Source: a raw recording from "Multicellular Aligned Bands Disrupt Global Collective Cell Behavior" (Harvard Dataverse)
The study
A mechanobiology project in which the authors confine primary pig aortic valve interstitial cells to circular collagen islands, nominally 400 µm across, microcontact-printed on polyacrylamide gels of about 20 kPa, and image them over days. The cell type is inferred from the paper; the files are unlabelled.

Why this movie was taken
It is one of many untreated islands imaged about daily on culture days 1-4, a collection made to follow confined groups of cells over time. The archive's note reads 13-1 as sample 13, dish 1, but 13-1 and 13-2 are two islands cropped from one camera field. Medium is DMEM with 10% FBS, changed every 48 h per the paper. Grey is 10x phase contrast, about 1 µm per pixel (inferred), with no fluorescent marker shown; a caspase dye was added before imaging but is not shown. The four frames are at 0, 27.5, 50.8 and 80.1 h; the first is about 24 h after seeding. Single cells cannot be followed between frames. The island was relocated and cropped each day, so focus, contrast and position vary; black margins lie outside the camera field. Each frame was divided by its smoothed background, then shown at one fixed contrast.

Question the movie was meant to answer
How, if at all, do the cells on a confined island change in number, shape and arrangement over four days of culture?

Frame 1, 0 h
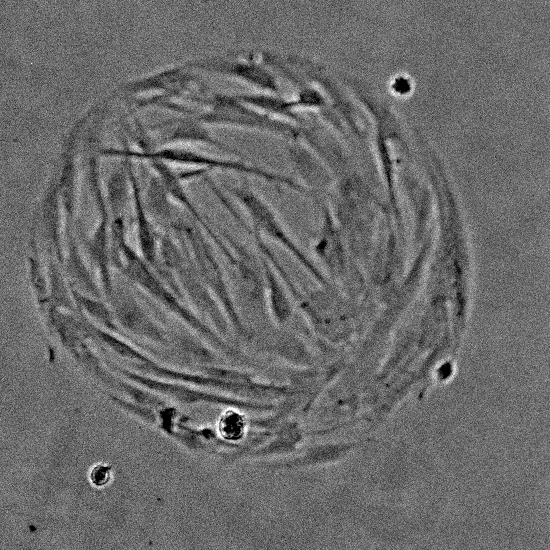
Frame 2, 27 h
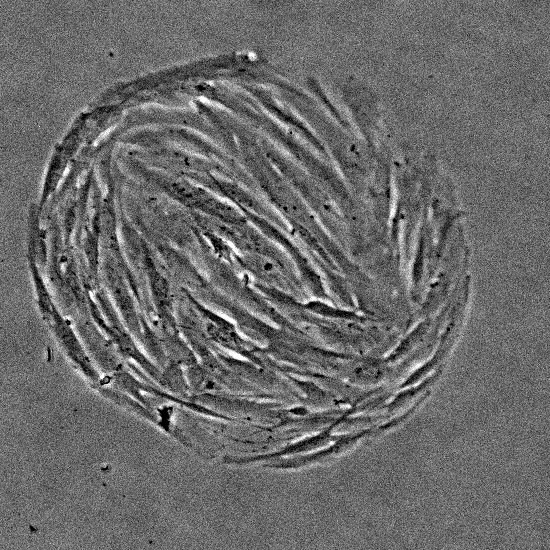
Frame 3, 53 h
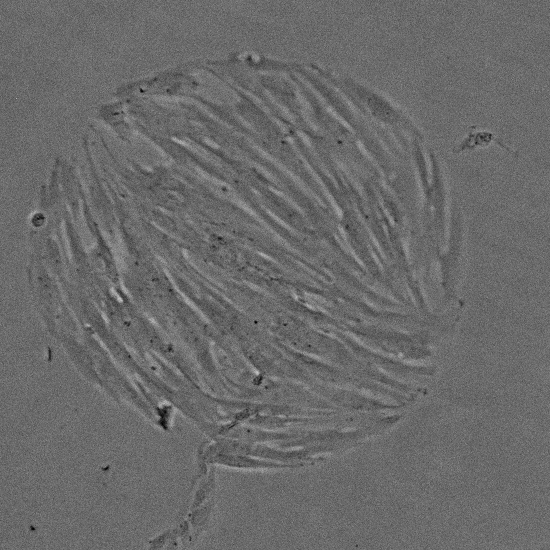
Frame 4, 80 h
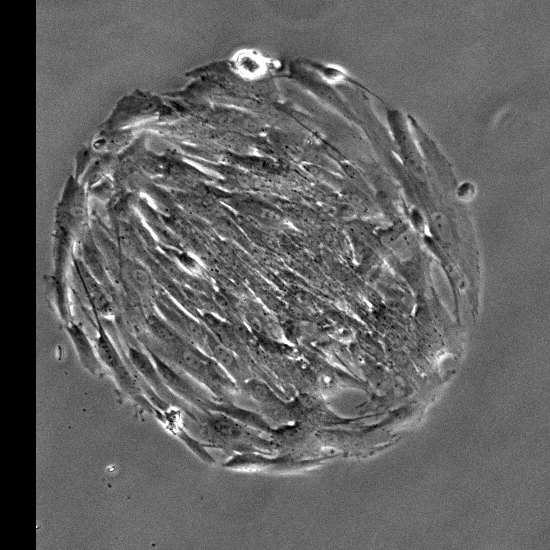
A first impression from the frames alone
Cells escape from the flank of the aligned layer, across its axis, not from the ends where spindles point outward. At 53 h the spindles meet the boundary nearly end-on at the upper-left and lower-right, where contact guidance should carry cells out most easily. Instead the strand leaves the lower-left flank, roughly perpendicular to the interior axis, at a notch between the oblique band and a more horizontal group of cells along the lower rim. At 27 h the same stretch already looked thinner and paler than the rim on either side. The escape may therefore be a seam between two cell groups peeling open, or cells meeting stray collagen, and not axial outflow. The site and geometry are seen; the mechanism is inference.

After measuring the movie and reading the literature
Brief off-island strands on one day of culture
A strand of cells lies across the edge of a printed cell island beside its aligned band at one daily visit only; two of three other islands also show strays at that visit, and the exits are not at unusual seams, so a shared, temporary loss of confinement fits better than cells peeling open between two groups.

What cannot be tested comes first. Nothing here labels adhesive protein, records when medium was changed, shows the gel beyond the crop, or fills the day between visits. So the cause of the strand, and the direction in which its cells moved, stay unknown.

The strand is real. At 50.8 h a chain of lobed, translucent bodies crosses the lower-left edge of the island and leaves the view. Its signal is at the 99.9th percentile of random off-island paths; the same place at 0, 27 and 80 h is at the 56th, 81st and 76th. It is a single snapshot, not a process spanning frames 2-4.

The geometry is roughly as described. The strand runs 77 deg from the interior axis, and spindles meet the rim end-on at both poles. The exit is 59 deg from the pole, off the pole but not mid-flank.

The seam mechanism is not supported. It predicts an unusual change in cell direction at the site one visit earlier. Corrected for rim curvature, the jump ranks at the 57th, 72nd and 22nd percentiles in the three islands with strands, as chance would give (P = 0.49). Without that correction this island scores the 83rd. The site was low in texture at 27 h, about the 5th percentile, but the other two were at the 97th and 28th. Three sites cannot exclude a weak effect.

The other movies suggest a plainer reading. 3 of 4 islands carry strays at the 50.8 h visit, and by eye none of the 4 has a spread off-island cell at 27 or 80 h. Path tests agree for 13-1 and 2-1. In 27-2 the process is significant at 50.8 h (96.8th percentile) but too faint to be measured if it were present on other days. At 0 h, 2-1 has a blurred cell about on its rim and a fibre covers part of 27-2, so I do not claim absence then. Strays shared by one visit point to the culture rather than to one island's architecture; that is inference from four islands.

A cross-axis preference is not excluded, but three hand-picked exits give only P = 0.105, and 0.12-0.20 with fainter ones added.

Cropping hides the strand's far end; background division and contrast cannot have made it. The source paper could not be opened, and its record is silent. The nearest work opened is crosswise bilayering of myoblast sheets. What remains new is small: brief strands outside 3 of 4 islands at one visit, cause unknown.

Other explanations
1) A seam between two groups peels open (first reader). For: small notch; low texture at 27 h; 83rd-percentile jump if curvature is not removed; one off-tangent sector nearby at 53 h. Against: curvature-corrected seam percentiles one visit earlier are 57, 72 and 22 in the three islands, mean 50, P = 0.49 against uniform; off-tangent mean 34, P = 0.83; low texture P = 0.36. Three sites have little power, so this fails to support it rather than excluding it. About 0.12. 2) Stray collagen under the strand. For: discrete narrow path. Against: path empty at 27 and 80 h, though cells could simply leave it. Needs labelled collagen; not run. About 0.15. 3) A strand bridging to, or arriving from, another island or a settled sheet. For: far end out of the crop; a collinear spindle overlies the layer inside the notch; isolated cells the same day. Against: nothing decisive. About 0.2, partly overlapping the best reading. 4) Artefact of projection, averaging or excerpting. There is no projection or averaging. Background division and fixed contrast change visibility between frames but cannot draw a lobed strand, and in 13-1 and 2-1 the signal would clear the 95th percentile of controls at 27 and 80 h. The daily crop does hide the far end and limits the stray count. Under 0.03 for the strand itself.

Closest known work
Nearest opened: PMC10019763 (passages): elongated myoblasts bilayer crosswise at stationary +1/2 defects, with 'sideways' collective migration and secreted matrix. Same: aligned spindle cells moving across an axis. Different: within a continuous sheet, followed in time, not off a printed island. PMC8478414 (passages): fibroblasts on circular printed patterns, circumferential or radial at the rim; same geometry, no escaping strands in the passages read. PMC5752030 (passages): printed patterns on 5-25 kPa polyacrylamide, microcontact printing less faithful than lift-off, lamellipodia up to 5 um beyond lift-off edges within 16 h; same substrate class, epithelial cells, no day-scale escape. PMC10334361: source paper, could not be opened. Left as new: only a transient off-island strand in 3 of 4 valve-cell islands at one visit, cause unknown.

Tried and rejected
First off-island segmentation was dominated by noise, debris and bad circles; discarded. The stricter detector finds strays in 13-1, 27-2 (merged with a crystal) and 2-1 but also debris, rim edges and halos, and misses the 27-2 margin cell, so no automatic count is claimed. A first path test used controls crossing the rim; replaced in checks. The uncorrected seam score includes rim curvature; replaced in a check. In a check the 27-2 process at 0 h scores 99.7th percentile at 54% coverage, which I attribute to the large fibre there; the 27-2 right cell gave no value at 27 or 50.8 h. Registration of 2-1 frame 4 used circle centres, not debris. Circles, exits and paths were placed by eye.

